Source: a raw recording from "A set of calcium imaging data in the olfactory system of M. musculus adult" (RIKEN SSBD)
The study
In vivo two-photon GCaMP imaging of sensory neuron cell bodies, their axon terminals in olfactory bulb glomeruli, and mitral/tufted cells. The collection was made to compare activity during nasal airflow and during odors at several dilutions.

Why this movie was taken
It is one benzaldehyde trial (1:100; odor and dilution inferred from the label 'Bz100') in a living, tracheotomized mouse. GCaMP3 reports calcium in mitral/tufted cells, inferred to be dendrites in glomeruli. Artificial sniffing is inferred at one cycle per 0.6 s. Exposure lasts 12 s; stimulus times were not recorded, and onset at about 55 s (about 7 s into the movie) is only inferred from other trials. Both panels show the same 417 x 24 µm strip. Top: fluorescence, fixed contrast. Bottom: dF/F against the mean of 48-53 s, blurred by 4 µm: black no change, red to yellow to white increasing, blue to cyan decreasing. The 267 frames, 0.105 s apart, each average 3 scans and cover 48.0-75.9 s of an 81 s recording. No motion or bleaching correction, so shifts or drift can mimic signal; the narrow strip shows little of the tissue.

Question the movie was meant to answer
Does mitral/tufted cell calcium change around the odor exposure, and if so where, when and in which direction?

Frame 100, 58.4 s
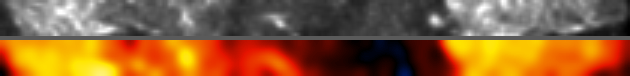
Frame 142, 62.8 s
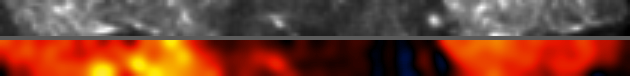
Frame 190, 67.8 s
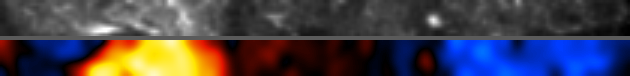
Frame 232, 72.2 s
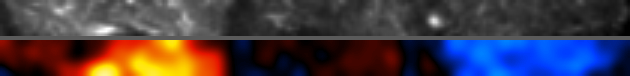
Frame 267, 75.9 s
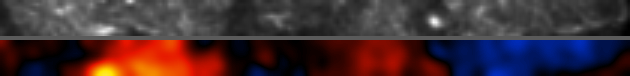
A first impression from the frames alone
Late patch loses its deep sniff troughs and surges just as its neighbours' last bursts end. Seen: the kymograph through the late patch shows regular deep troughs every sniff from about 57.5 s to 66.9 s. They are replaced almost at once by a nearly continuous plateau from about 67.1 to 69 s, higher than any odor-period peak. The notes place the last bursts of both early glomeruli at 66.9 s and the patch's peaks near their troughs. Inference: each neighbour burst may impose a short inhibition on the patch through periglomerular, short-axon or granule cells, and removing the bursts releases it. Such rhythmic cross-glomerular gating would explain both the half-cycle offset and the off-surge with one mechanism. Alternative: the patch's own sensory input changes from pulsed to continuous when odor delivery stops.

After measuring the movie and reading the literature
One glomerulus rises when odor-driven neighbours stop
In four repeats of one odor test in a mouse, a slowly recruited patch of output-neuron dendrites was dimmest at each neighbour burst (57 of 57 measured sniffs) and rose further when the odor-driven bursts stopped, but the movies cannot tell whether the neighbours were holding it down or its own sensory input has that timing.

The cause cannot be decided here: no sensory-terminal movie of this patch and no silencing of its neighbours exists. What can be decided is the activity itself, in one patch, one field, one odor and presumably one mouse.

During benzaldehyde, dendrites in early glomeruli burst with every artificial sniff. A patch between them joins 1.5-2 s later and is active in the other half of the cycle. It is lower at the neighbour burst than half a cycle either side in 57 of 57 sniffs across four of four trials, and its troughs average within about 0.02 s of the burst peaks. A static soma in the strip stays nearly flat.

Offset is equally reproducible. After the last right-glomerulus burst, near 67 s, the patch climbs as usual for 0.2 s, then keeps climbing when it would normally turn down, in four of four trials. It returns to its odor-period mean about 5 s later. The right glomeruli fall below baseline.

Three parts of the description are too strong. The plateau exceeds every odor peak in the patch core (8 of 8 comparisons) but in only one of four trials near the kymograph column. The sniff rhythm shrinks and shifts rather than vanishing, and the left glomerulus keeps about a third of its rhythm.

On mechanism the evidence is split. For release from the neighbours: the surge departs as the next burst fails to build. Against: just after odor the left glomerulus still pulses, yet the main patch region lags it by only 0.14-0.28 cycle, excluding antiphase in four of four trials; before odor the two are nearly in phase; the largest early bursts cause no visible dip; trough depth ignores burst size over 57 sniffs. Each has limits. Bleed-through can bias weak phases, burst size hardly varies, and in the main trial antiphase to the left glomerulus returns at 72.7-75.2 s, which goes against my reading.

I lean slightly to the patch's own late, facilitating input (40%) over cross-glomerular gating (33%) and general odor-evoked inhibition that ends with the odor (22%). Glutamate imaging supports input-driven diversity.

The nearest work opened reports opposite on and off responses in mouse mitral/tufted glomeruli and itself suggests release from inhibition. Left as new is the combination: a glomerulus excited during odor, alternating within each sniff, then rising within one cycle of its neighbours' last burst. The presumed source, Iwata et al. 2017, could not be read and may plot these trials. Terminal imaging, or skipping single sniffs, would separate the accounts.

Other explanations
(1) Cross-glomerular gating by each neighbour burst, the first reader's view (about 33%).
For: 57/57 sniffs with the patch low at the burst; surge 0.3 s after the last trough in 4/4; return of antiphase late in the main trial; the antiphase and surge maps overlap in 4/4 (whole-strip r about -0.96, inflated by the neighbours' own fall).
Against: post-odor and pre-odor phases above. Detrended per-sniff correlation with the patch, n=57: G1 -0.01 (CI -0.27 to 0.23), G2 -0.15 (-0.40 to 0.11), G3 -0.03 (-0.29 to 0.23). The measure works: G1~G2 0.66, G2~G3 0.55, PATCH~PATCHL 0.77.
Limit: burst sizes vary by only 0.026-0.035, so proportional inhibition by G2 or G3 is not excluded; saturating inhibition, or inhibition from outside the strip, is untouched. A shared sniff clock makes timing alone non-causal.

(2) General odor-evoked inhibition ending with the odor, plus input-set sniff phase (about 22%). Explains the surge, not by itself the half-cycle offset. Untested.

(3) Artefact of motion, focus, colour or scan timing (under 3%): static soma flat, repeats 4/4.

(4) Airflow stopping at offset: disfavoured; G1 keeps a rhythm of 0.59-0.61 s after odor in 4/4.

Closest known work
Nearest: PMC13066794 (passages opened). Mouse mitral/tufted glomeruli show opposite on and off activity lasting seconds after odor; the authors suggest release of odor-evoked local inhibition. Same: opposite off changes in neighbouring glomeruli and the release idea. Left as new: this patch is strongly excited during odor, alternates with neighbours within each sniff, and leaves that rhythm within one cycle of the last burst.
PMC8059884 (passages opened): glutamate input to mitral/tufted dendrites shows variable latency, slow facilitation and suppression closely matched by calcium. Differs: no half-cycle pair with off-surge in passages read.
PMC6597857 (passages opened): artificial inhalation; inhalation-linked suppression in 2-9% of responses. Differs: single cells.
PMC3578271 (passages opened): OFF responses of juxtaglomerular neurons. Differs: cell type, no sniff phase.
PMC7378796 (passages opened): preferred sniff phases of sensory terminals and tufted/mitral cells. Differs: no odor offset in passages read.
PMC3610170 (passages opened): apparent offset responses from sniff bursts in awake mice. Differs: sniffing here is inferred to be artificial and fixed.
PMC6397952 (abstract only): cells preferring concentration decrements.
PMC6367436, PMC4801895 (abstracts only): lateral inhibition between mitral/tufted cells; the first calls strong lateral inhibition scarce.
PMC4633092 (interglomerular gating): not openable.

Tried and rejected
Trough depth against burst size: null in each trial and pooled; positive controls pass, but underpowered. Column-by-column surge: narrowed 'higher than any odor peak' to the patch core. Motion, clipping and bleed-through as causes of the antiphase or surge: rejected. Pump stop: disfavoured. Dip at first neighbour bursts: none seen, weak test. Early vs late odor: G2 amplitude declines slightly in 4/4; patch amplitude shows no matching decline in most trials, but falls slightly in trial 2. Post-odor phase as an argument against G1 gating: holds for 5 s in PATCH, but the main trial returns to antiphase at 72.7-75.2 s, so I lowered my preferred account.

